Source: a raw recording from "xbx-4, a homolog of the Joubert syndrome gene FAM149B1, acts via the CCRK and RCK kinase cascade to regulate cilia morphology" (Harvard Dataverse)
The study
The authors examine XBX-4, the worm homolog of the Joubert syndrome protein FAM149B1, in sensory cilia. The collection holds GFP time-lapses of amphid, phasmid and AWA cilia in wild type and in mutants of dyf-18, which encodes the worm CCRK kinase, made for kymographs and particle velocity measurements.

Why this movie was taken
It is one of several wild-type phasmid recordings. It shows the tail of a live worm, where the phasmid cilia lie. The single grey channel (488 nm) is XBX-4::GFP, expressed from the xbx-4 promoter (promoter and tag order inferred from the file name). Dendrites and tissue autofluorescence may also appear. Single plane, 512 x 512 px, 0.133 µm per pixel, 358 frames about 0.301 s apart (0 to 107.4 s). No stimulus is recorded; age, immobilisation and body orientation are unknown. Frames are lightly smoothed at fixed contrast with gamma 0.5, so the brightest spots may clip; there is no bleach correction. The stack was probably motion-aligned, so shifting black edges and whole-image jumps or rotations can be artefacts. All recordings were deposited, including ones filed as not moving or discarded; which group this one belongs to is not stated.

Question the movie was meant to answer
How is XBX-4::GFP distributed in wild-type phasmid cilia, and do any GFP particles move along them, in which direction and how fast?

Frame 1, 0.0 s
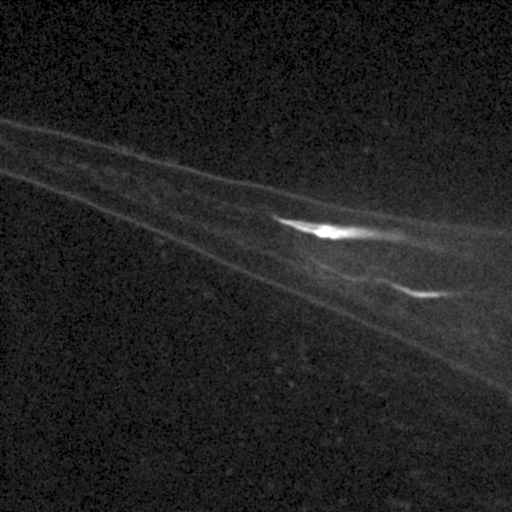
The phasmids are paired chemosensory organs in the worm's tail. On each side, the PHA and PHB neurons send dendrites backward, each ending in a cilium that passes through a channel made by glia and opens to the outside through the cuticle. In worm cilia, kinesin-2 motors carry intraflagellar transport trains toward the tip at roughly 0.7 to 1.3 µm/s, and dynein-2 returns them. The experiment asks where XBX-4 sits along this route, and whether it travels as particles as trains do or is held in place or diffuses.

The body narrows toward the tail tip between two faint cuticle lines, so the ciliary tips should point toward the narrow end. XBX-4::GFP is concentrated in one phasmid, most strongly in a swelling that is probably the ciliary base and adjoining dendrite ending, although clipping hides any structure inside it. From there, signal runs about 7 µm tailward and seems to split into two strands, fitting PHA and PHB cilia side by side. On the headward side it fades into a blurred process, probably dendrites leaving the focal plane.

A dimmer, wavy line deeper in the tail could be the opposite phasmid, another neuron's process or autofluorescent rectal cuticle. One frame fixes the distribution but cannot show transport.

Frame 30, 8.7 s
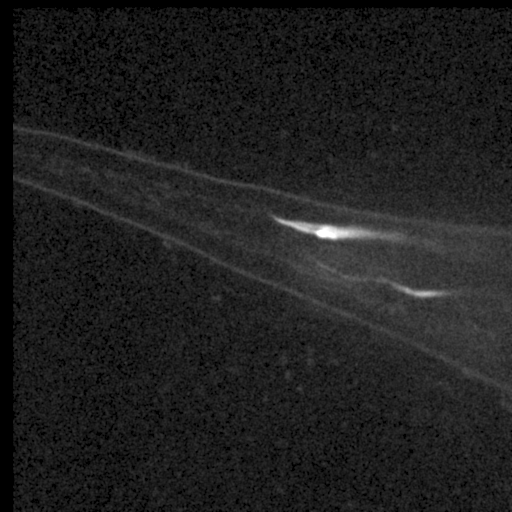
The phasmid neurons keep XBX-4::GFP in the same overall layout for nearly nine seconds, but a faint part of it seems to be moving. The probable ciliary base stays by far the brightest region, and signal still fills the cilia to nearly the same distal end, with the two strands faintly separable. Followed at the full 0.3 s sampling, small intensity ripples along the cilia shift tailward more than headward, at roughly 0.9 µm/s, which is close to published train speeds. The evidence from this short stretch is weak, and no single particle stands out from the noise. At that speed material would cross 7 µm cilia in about 8 s, so a steady profile could be maintained while XBX-4 turns over.

The mid-cilium and the headward process look slightly dimmer, more likely from bleaching or a small focus change than from XBX-4 leaving; clipping hides any change in the core of the base. The worm slid about 2 µm in the field, and alignment has largely cancelled that drift, so it is not movement within the cilia.

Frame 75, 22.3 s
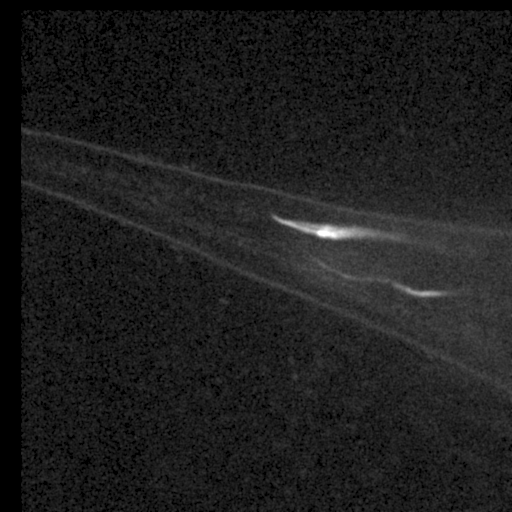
The phasmid neurons keep XBX-4::GFP at the probable ciliary base and out to nearly the same distal end for another 13.6 s, while faint ripples of it travel from base toward tip. The ripples drift tailward at about 0.6 to 0.9 µm/s in both strands, far more than headward, and the cuticle and the deeper line show no such drift. That direction and speed fit anterograde intraflagellar transport, in which kinesin-2 trains carry material outward (about 0.75 to 0.8 µm/s in the middle segment of worm cilia, PMC3112216). XBX-4 is therefore probably carried by trains or moves with them. The ripples are only a few per cent of the local signal, so most XBX-4 here is a steady background, and no single particle is secure.

The base has dimmed gradually, and its saturated area has shrunk. A compact, very bright swelling now stands out beside a fainter one, each roughly in line with one of the two strands. This is probably the PHA and PHB ciliary bases lying side by side, previously merged by clipping, rather than XBX-4 redistributing. Bleaching or slight defocus best explains the dimming, since no matching gain appears along the cilia.

The deeper line keeps its shape and its brighter headward end, which leaves its identity open.

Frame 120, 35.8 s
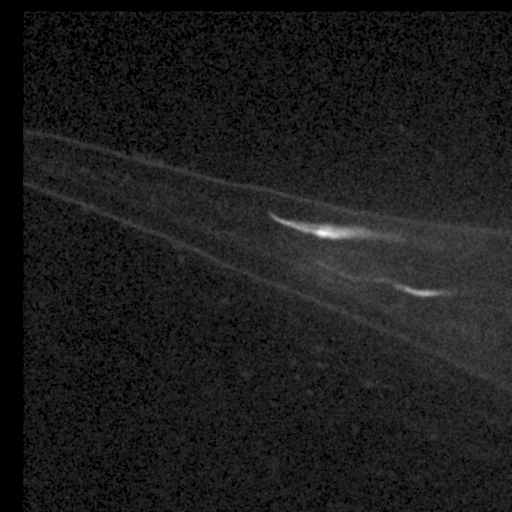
The phasmid neurons continue to move a small fraction of XBX-4::GFP tailward along their cilia, while most stays at the probable ciliary base and in a continuous ciliary pool. The tailward drift is at its clearest so far, about 0.8 µm/s in both strands, and no comparable headward drift appears. Anterograde trains would produce this. Material returning on dynein-2 must also exist if trains recycle, but it is evidently too faint or too dispersed to see here.

The visible distal end comes to lie only about 0.1 to 0.2 µm farther tailward, gradually, while the base stays put. Ciliary growth is an unlikely cause on this timescale. The worm probably tilted or changed depth slightly, bringing a different stretch of the distal cilia into focus.

The bright base continues to dim without a matching gain in the cilia, which again fits bleaching or focus change. The fainter neighbouring swelling now blends into a shoulder, so its reading as a second ciliary base is less secure than I suggested at 22.3 s.

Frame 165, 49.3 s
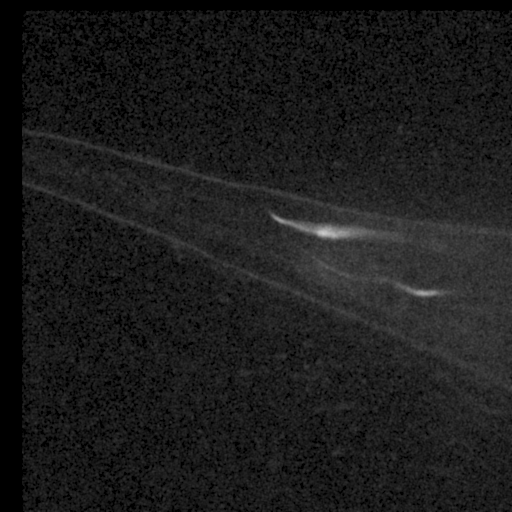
The phasmid neurons keep the same XBX-4::GFP layout for another 13.5 s, strongest at the probable ciliary base and lower along the cilia, while faint ripples still run tailward at about 0.7 µm/s. The persistence of outward movement at train speed through the decline in signal argues for continuing transport rather than a single burst.

The base dims further and is no longer clipped, while the most distal stretch holds its brightness and even gains slightly. Even bleaching would dim both in proportion, so the distal cilia are probably coming into focus as the base and middle leave it. Delivery of XBX-4 to the tips by the outward traffic could add to this, but the ripples are too small to measure how much arrives. The visible distal end advances only another 0.1 to 0.2 µm, a slow drift that fits a change of posture or depth better than growth. With clipping gone, the base looks like a broad, uneven swelling, which still does not separate PHA from PHB.

The tailward part of the deeper line sharpens and fades irregularly while its brighter headward end stays put, fitting small depth changes rather than transport.

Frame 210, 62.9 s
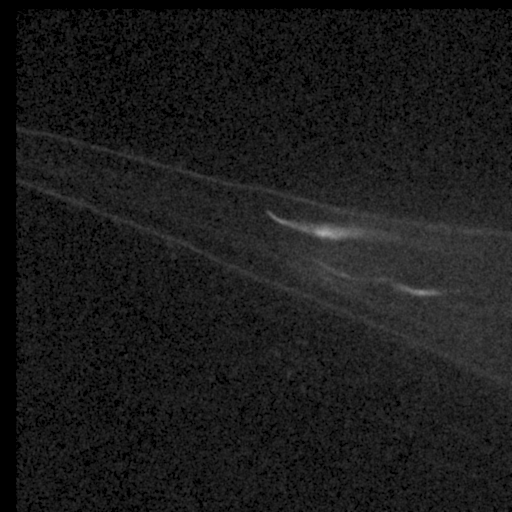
The phasmid neurons still hold XBX-4::GFP mostly at the probable ciliary base, with a lower, continuous signal to the ciliary tips. The main change is at the distal end, which becomes visible roughly 0.4 to 0.5 µm farther tailward while the base and the deeper line stay within about 0.1 µm. The very end brightens as the stretch just behind it dims, so a bent distal segment is probably turning into the focal plane. Growth by this much in 13 s is unlikely.

The base and most of the cilia lose about a third of their signal, which fits bleaching of the whole phasmid. Any fresh XBX-4::GFP arriving from the dendrites is evidently too little or too slow to offset the loss, although a small depth change could add to it.

Transport is harder to see in this interval: ripples still lean tailward rather than headward, but weakly and at a poorly defined speed. With the signal falling and the focus moving, this need not mean that traffic slowed. A short stretch of the deeper line brightens at its bend, but nothing can be followed travelling from it, so brief refocusing is likelier than a particle.

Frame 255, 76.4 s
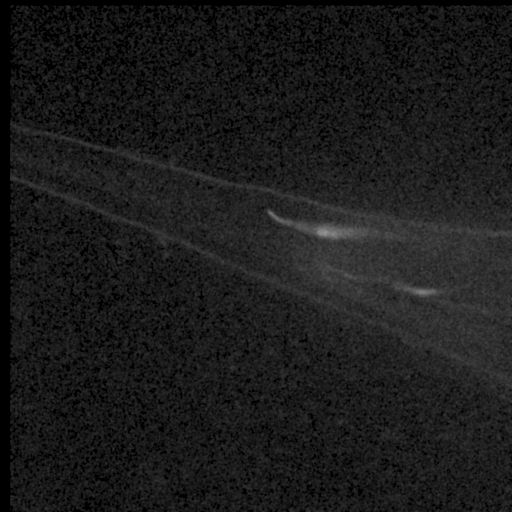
The phasmid neurons keep XBX-4::GFP in the same arrangement, brightest at the probable ciliary base and continuous to a distal end that stays within about 0.3 µm of where it was. Faint ripples again run tailward, at about 0.6 µm/s, with no comparable headward movement, so outward transport outlasts the poorly resolved interval before.

The signal does not fade evenly. The most distal stretch stays crisp and its very end brightens, while the middle of the cilia, the base and the headward process look softer or fainter. The deeper line also blurs and dims at its brighter end. Bleaching alone should not spare the distal cilia, so a slight tilt or depth change probably adds to it. Delivery of XBX-4 to the tips could also leave them relatively bright, and the outward movement makes that possible, but the softening of the base and middle points first to focus.

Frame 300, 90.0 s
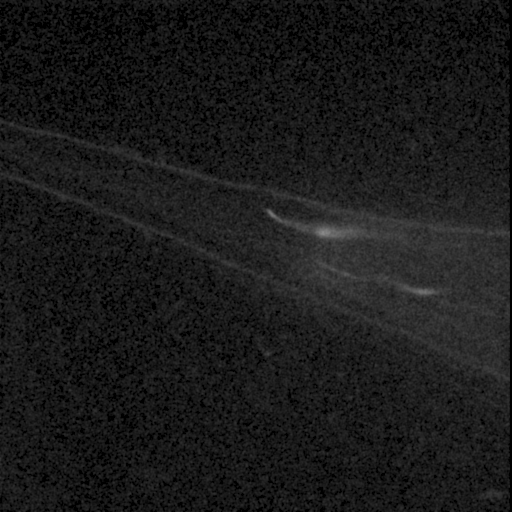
The phasmid neurons keep XBX-4::GFP brightest at the probable ciliary base and visible to a distal end that again moves only about 0.2 µm, so the cilia neither grow nor shrink measurably. Ripples along the cilia still shift mainly tailward, at about 0.8 µm/s, as anterograde trains would. A weaker headward component near 1.2 µm/s, within the published range for dynein-2 return traffic, barely rises above noise and is not secure. The base and headward process are fainter and slightly softer, while the distal stretch stays crisp; continued bleaching plus a slight tilt still explains this most simply.

The deeper line runs about 14 µm tailward from its bright headward end, roughly twice the length of the phasmid cilia. If it is one continuous structure, it is too long to be just the opposite phasmid's cilium. Its bright end has faded to about a third of its starting level, more than the body cuticle has, as a GFP-filled process would. A dendrite, perhaps of the opposite phasmid, is therefore likelier than autofluorescent rectal cuticle for that end, although focus change contributes and overlapping structures remain possible.

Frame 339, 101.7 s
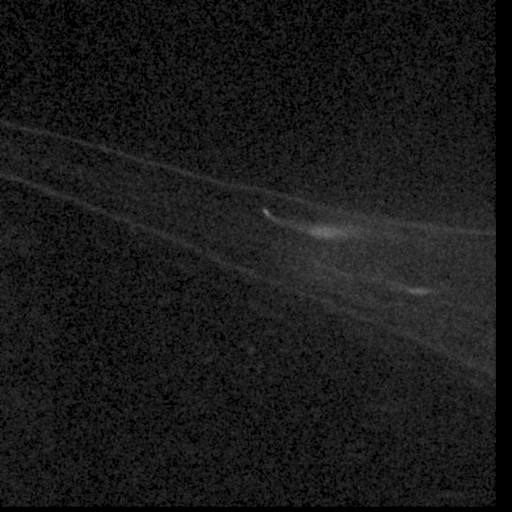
The phasmid neurons keep XBX-4::GFP at the probable ciliary base and out to the ciliary tips, and faint ripples still travel tailward along the cilia at about 0.8 µm/s, clearly exceeding any headward movement. Outward transport therefore continues even though bleaching has removed most of the signal.

What changes most visibly is how the tail lies in the focal plane. The base broadens into a dim, diffuse swelling and the middle of the cilia softens, while only about the last micrometre stays crisp, as a compact bright end. XBX-4 delivered to the tips and held there could look like this, and outward traffic could supply it. But the end itself dims over this interval, so no gain at the tips is seen, and loss of focus over the rest of the cilia is likelier.

The whole tail slips tailward by about 0.2 to 0.3 µm after 99.9 s, and at 101.7 s the cilia and the deeper line jump together by roughly half a micrometre for a single moment. That is tail movement or an alignment error, not ciliary growth. The worm also slides about 2 µm against its surroundings, largely cancelled by alignment. The deeper line's tailward part blurs again, so depth changes as well as tilt.

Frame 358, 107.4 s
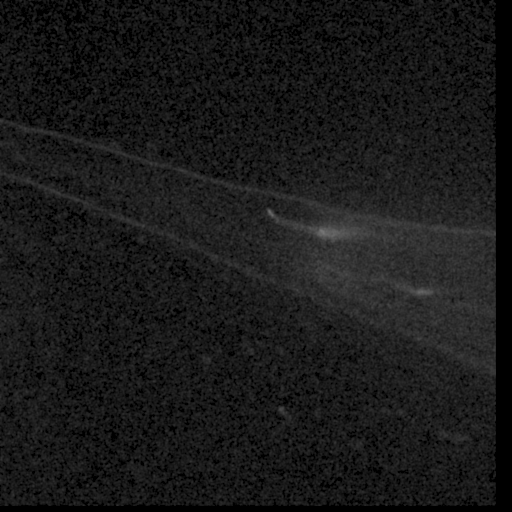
The phasmid neurons end the recording with XBX-4::GFP where it began, at the probable ciliary base and along the cilia to their tips. The distal end and the deeper line drift a few tenths of a micrometre farther tailward until about 104 s and then return together. They share the shift, so this is tail movement or residual alignment error, not a change in ciliary length.

The base stays broad and continues to fade slowly, and the crisp distal stretch dims too, so no further XBX-4 gathers visibly at the tips. The middle of the cilia remains blurred.

These last 6 s are too short and dim to measure transport: any tailward lean in the ripples is marginal, and no single particle can be followed. A persistent, base-weighted XBX-4 distribution is what they show directly.

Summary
Phasmid neurons PHA and PHB sense chemicals through cilia at their tailward dendrite endings. In worm cilia, kinesin-2 carries trains from base to tip and dynein-2 returns them; this movie asks whether XBX-4 travels similarly. At 0 s XBX-4::GFP fills a swelling, probably the ciliary base and dendrite ending, and extends about 7 µm tailward in what look like two strands. By 22.3 s less clipping reveals a compact bright core beside a fainter swelling, possibly two bases. Through most of the movie, faint ripples of a few per cent move tailward along both strands at about 0.7 µm/s, most clearly from about 9 to 49 s and again from 90 to 102 s, as anterograde trains would. The base and middle of the cilia fade to roughly a tenth of their starting signal, through bleaching and loss of focus. The very end of the cilia brightens until about 90 s, and the visible distal end settles roughly 1 µm tailward of its starting place while the base stays put, more likely because a bent distal stretch comes into focus than through growth. At 107.4 s the base-weighted layout remains.

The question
Largely answered for distribution and outward movement. XBX-4::GFP lies along the cilia and is strongest at the probable base throughout, best seen at 0 and 22.3 s and still present at 62.9, 90.0 and 107.4 s. Clipping prevents an early base-to-cilium ratio, and the base is identified by position, without a marker. At the full 0.3 s sampling, signal moves tailward, from base to tip, at about 0.7 µm/s pooled (0.6 to 0.9 in most intervals). The cuticle, the deeper line and strips beside the cilia do not show it, and another wild-type phasmid recording gives 0.8 to 1.1 µm/s tailward. This is near published middle-segment train speeds of about 0.75 to 0.8 µm/s (PMC3112216), so XBX-4 probably moves with anterograde trains, though no train marker was imaged. The speed is an average from many faint ripples; no single particle is secure. Return traffic was not established: headward ripples of about 6% of the local signal would have shown when pooled over half the movie, but weaker ones could be missed.

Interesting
1. The very end of the cilia brightens about threefold by 90 s despite bleaching, in a segment that bends toward the cuticle, while the middle fades and widens. Outward transport could deliver XBX-4 there, but focus is likelier because the end also becomes narrower as it brightens; low confidence in delivery. Z-stacks with a membrane marker, plus photobleaching of the tip, would test this.

2. The signal at 0 s splits into two strands, and at 22.3 s the swelling is uneven. PHA and PHB may hold different amounts of XBX-4; low to moderate confidence, because depth could also cause this and the second swelling later merges. Cell-specific markers and a transition-zone marker would identify each cilium and base.

3. The deeper line keeps a bright headward end and runs about 14 µm, long for one phasmid cilium. Its bright end fades to roughly a quarter, while the cuticle keeps about half, and another wild-type tail shows a similar faint, wavy process beside a bright dendrite. A GFP-filled neurite is therefore likelier than rectal cuticle, perhaps a dendrite of the opposite phasmid, since XBX-4 is expressed in phasmid neurons (PMC13126320); moderate confidence. Imaging untagged worms would test autofluorescence, and dye-filling with a z-stack would test for the opposite phasmid.

